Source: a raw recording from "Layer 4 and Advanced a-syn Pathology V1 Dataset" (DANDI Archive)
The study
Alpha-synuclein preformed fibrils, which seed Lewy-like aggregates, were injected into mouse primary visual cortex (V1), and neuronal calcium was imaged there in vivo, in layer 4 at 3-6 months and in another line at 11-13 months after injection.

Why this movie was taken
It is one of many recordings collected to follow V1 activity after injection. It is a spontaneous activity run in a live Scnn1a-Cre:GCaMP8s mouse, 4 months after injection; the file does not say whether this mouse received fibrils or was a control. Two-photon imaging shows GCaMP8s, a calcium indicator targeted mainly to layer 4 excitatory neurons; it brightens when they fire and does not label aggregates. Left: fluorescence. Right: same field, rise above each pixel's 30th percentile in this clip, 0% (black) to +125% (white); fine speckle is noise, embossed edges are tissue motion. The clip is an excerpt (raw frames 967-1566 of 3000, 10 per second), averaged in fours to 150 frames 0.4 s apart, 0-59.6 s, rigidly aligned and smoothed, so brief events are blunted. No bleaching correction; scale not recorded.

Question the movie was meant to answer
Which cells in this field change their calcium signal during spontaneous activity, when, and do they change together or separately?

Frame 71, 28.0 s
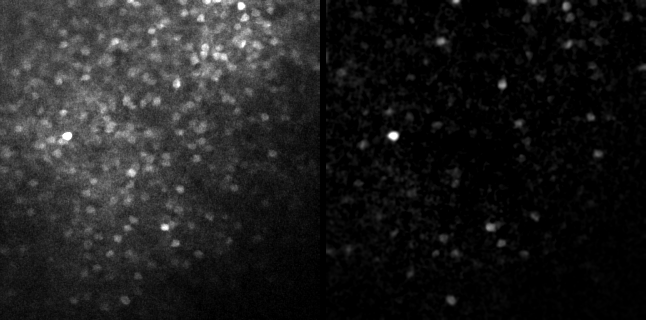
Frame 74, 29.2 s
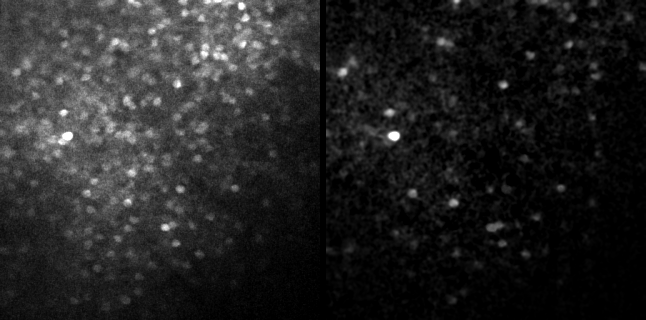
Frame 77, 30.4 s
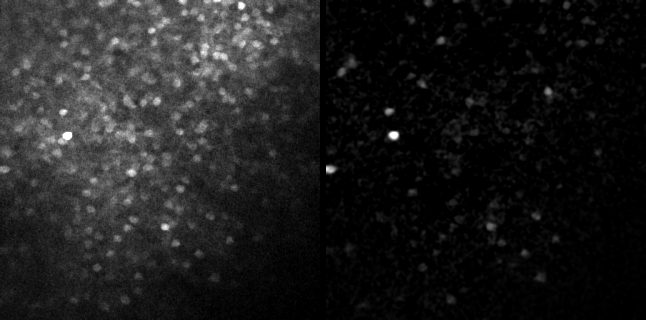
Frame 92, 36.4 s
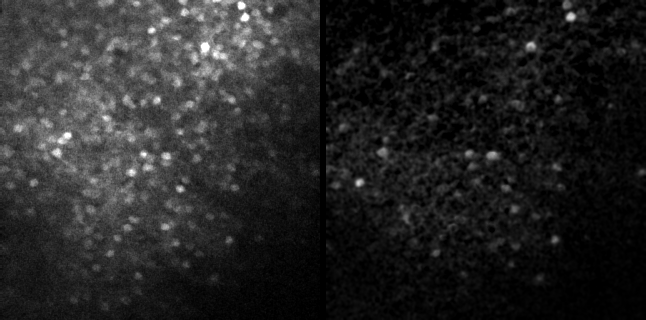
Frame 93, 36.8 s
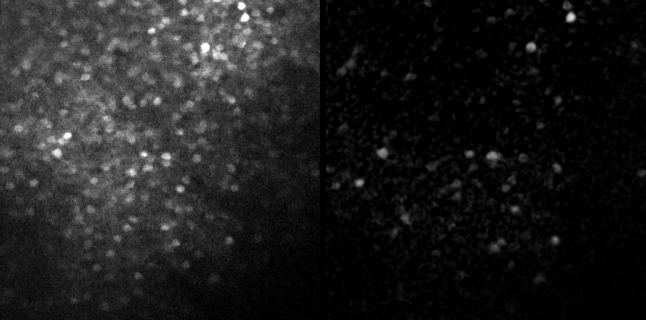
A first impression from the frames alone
Two near neighbours alternate dominance twice: A, then B, then A, then B. Seen: the neuron at the display ceiling at 56.0-59.6 s lies at the same position as the far cell that burst at 38.0-38.8 s; the notes treat them as separate events. Its close neighbour A is dominant at 27.2-30.4 s and still weakly raised at 34.0-35.6 s, then B is raised from 36.4 s. A is raised again at 47.6-54.8 s, then B takes over by 56.0 s as A fades. Inference: a repeated handover on a scale of about 10-20 s could mean membership of competing ensembles or shared inhibition. The tissue texture at 26-30 s resembles that at 47-53 s, both A periods, so a focal plane that favours A is a serious rival. Against it, A's soma stays visible in raw fluorescence while B is bright.

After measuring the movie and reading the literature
Two neighbouring neurons take turns, probably by chance
Two neighbouring nerve cells in mouse visual cortex really do light up in turn, twice each in one minute, but this much turn-taking between some pair is expected by chance among so many cells, and nothing measured shows that they compete.

The test that would settle this, exclusion of A and B across all 3000 raw frames, could not be run, and neither same-mouse movie opened shows the same field. What follows rests on one pair, two bouts each, in one clip.

The first reader saw something real. Two neighbouring cell bodies brighten in the order A, B, A, B between 26 and 60 s. They are separate somata, B is the same cell both times, and unsaturated edge pixels agree. Averaging did not make it: coarser bins give the same correlation. Excerpting matters more. The opposition is -0.64 in frames 68-150 but +0.02 in the first 67 and between -0.23 and +0.07 overall, and the clip cuts off the last B bout.

Nothing shows that one cell hands over to the other. B's first small rises occur while A is still up, and A is low for the first 15 s without B being active for most of it. A does decline before each main B burst, which is compatible with a handover but not evidence of one.

Chance accounts for it. Sliding B against A gives the same pattern in 17% of shifts. When every near pair may pick its best window, AB is fourth of 215, and all 200 shifted data sets contain a pair at least as negative. One planted exclusive pair was detected in 60 of 60 runs, so strong exclusion would show; weak exclusion could hide. In five other movies, excluding neighbours were not in excess.

Measurements against this reading: AB taken alone is unusual (1.3% to 4% of shifts), is the most negative near pair in the late window, and survives drift regression. Groups built around A and B late in the clip are opposed early (r -0.49), and each cell follows its own group there. But group-following is common (91 of 132 cells), and the opposition is reached by 7-14% of surrogates, vanishes on detrending and reverses after drift regression. A slow texture component tracks A and the groups, so focus drift may shape A's slow baseline, although it does not track B's bursts.

The record reports no such result and no source paper was found. The nearest opened paper, PMC4338011, already describes spontaneous pairwise correlations in mouse V1, and PMC8376248 describes neurons of opposite locomotion coupling. This mouse's injection status is unknown, so nothing bears on alpha-synuclein. Likeliest, inferred rather than shown: two separately driven cells, noticed because they are bright and adjacent.

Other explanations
1. Focus or slow drift as main cause (about 10%). For: the main component of quiet texture correlates 0.65 with A and 0.74 / -0.68 with cells grouped with A / B; the two A periods share residual texture (0.23-0.29), A against B does not (-0.23 to -0.02). Against: fast rises of about 1 dF/F in single somata, both somata stay visible, residual shift at most 0.62 px, the two B periods do not share texture (-0.11, -0.20), that component does not track B (-0.12), AB stays negative after regression, and regressors explain A (R2 0.55-0.59) no better than shifted A (median 0.56-0.60). The quiet texture may contain weak activity, so the depth proxy is imperfect.
2. Opposed ensembles or brain-state groups (about 8%). For: groups defined on frames 68-150 without A and B are opposed in held-out frames 1-67 (r -0.49), lower than most other late-anticorrelated pairs' groups (2% as low with dF/F traces, 9% with raw traces), and A and B follow their own groups there (0.80, 0.55; surrogates reach this in 1-3.5%), also after detrending (dF/F 0.67, 0.66; raw 0.29, 0.57). Against: own-group following is ordinary (91 of 132 cells exceed 0.3); shifted surrogates reach the between-group value in 7-14%; it vanishes on detrending (-0.05) and is about +0.2 after drift regression, where B no longer follows its group (-0.37; A 0.42); A and B themselves are uncorrelated in the held-out part (0.02). No running or pupil record.
3. Direct mutual inhibition (about 2%). For: A declines before each main B burst and B is low when A returns. Against: B's bumps overlap A at 34.4-35.2 s and 53.2-55 s, and A is low for the first 15 s while B is mostly low, so A's silence does not need B. Inhibition is not visible here.
4. Bleed-through, saturation or tracking error: rejected; separate somata, unsaturated edges agree.

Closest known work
Nearest opened: PMC4338011 (passages), awake and anaesthetised mouse V1 layer 2/3: spontaneous pairwise calcium correlations, strongest between close cells and falling with distance. Same kind of measure; differs in layer, dye and no alternating pair. PMC8376248 (passages): V1 layer 2/3 spontaneous activity, neurons positively or negatively correlated with locomotion; an ordinary route to opposed cells, but not layer 4 or neighbours. PMC5095518 (passages): V1 model in which mutual inhibition gives competitive groups; theory. PMC8643497 (passages): fibrils, S1 layer 2/3, correlations unchanged when stationary, raised during whisking; no exclusive pairs. PMC11888233 (passages): interdigitating locomotion modules in V1; no pair alternation. PMC11015011 (abstract): visually inactivated cells; evoked. PMC10774145 (abstract): stimulated V1 ensembles suppress cells beyond 30 um; the causal test missing here. Left as new: only this one unreplicated layer 4 pair, which chance explains.

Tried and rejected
Field matching with rotations and mirrors in two same-mouse movies: no convincing match. Bout detector on saturated raw traces misplaced A's bouts; replaced by dF/F traces (a check against). In a check AB's late r (-0.70) was among the lowest 20 of about 39,000 pairs, which looked striking until compared with shifted surrogates. Held-out groups: suggestive, lost on detrending. Drift regression does not remove AB's opposition, though its proxy tracks the groups. Coarser binning does not change AB. Not run: full 3000 raw frames and 10 Hz timing (not available).

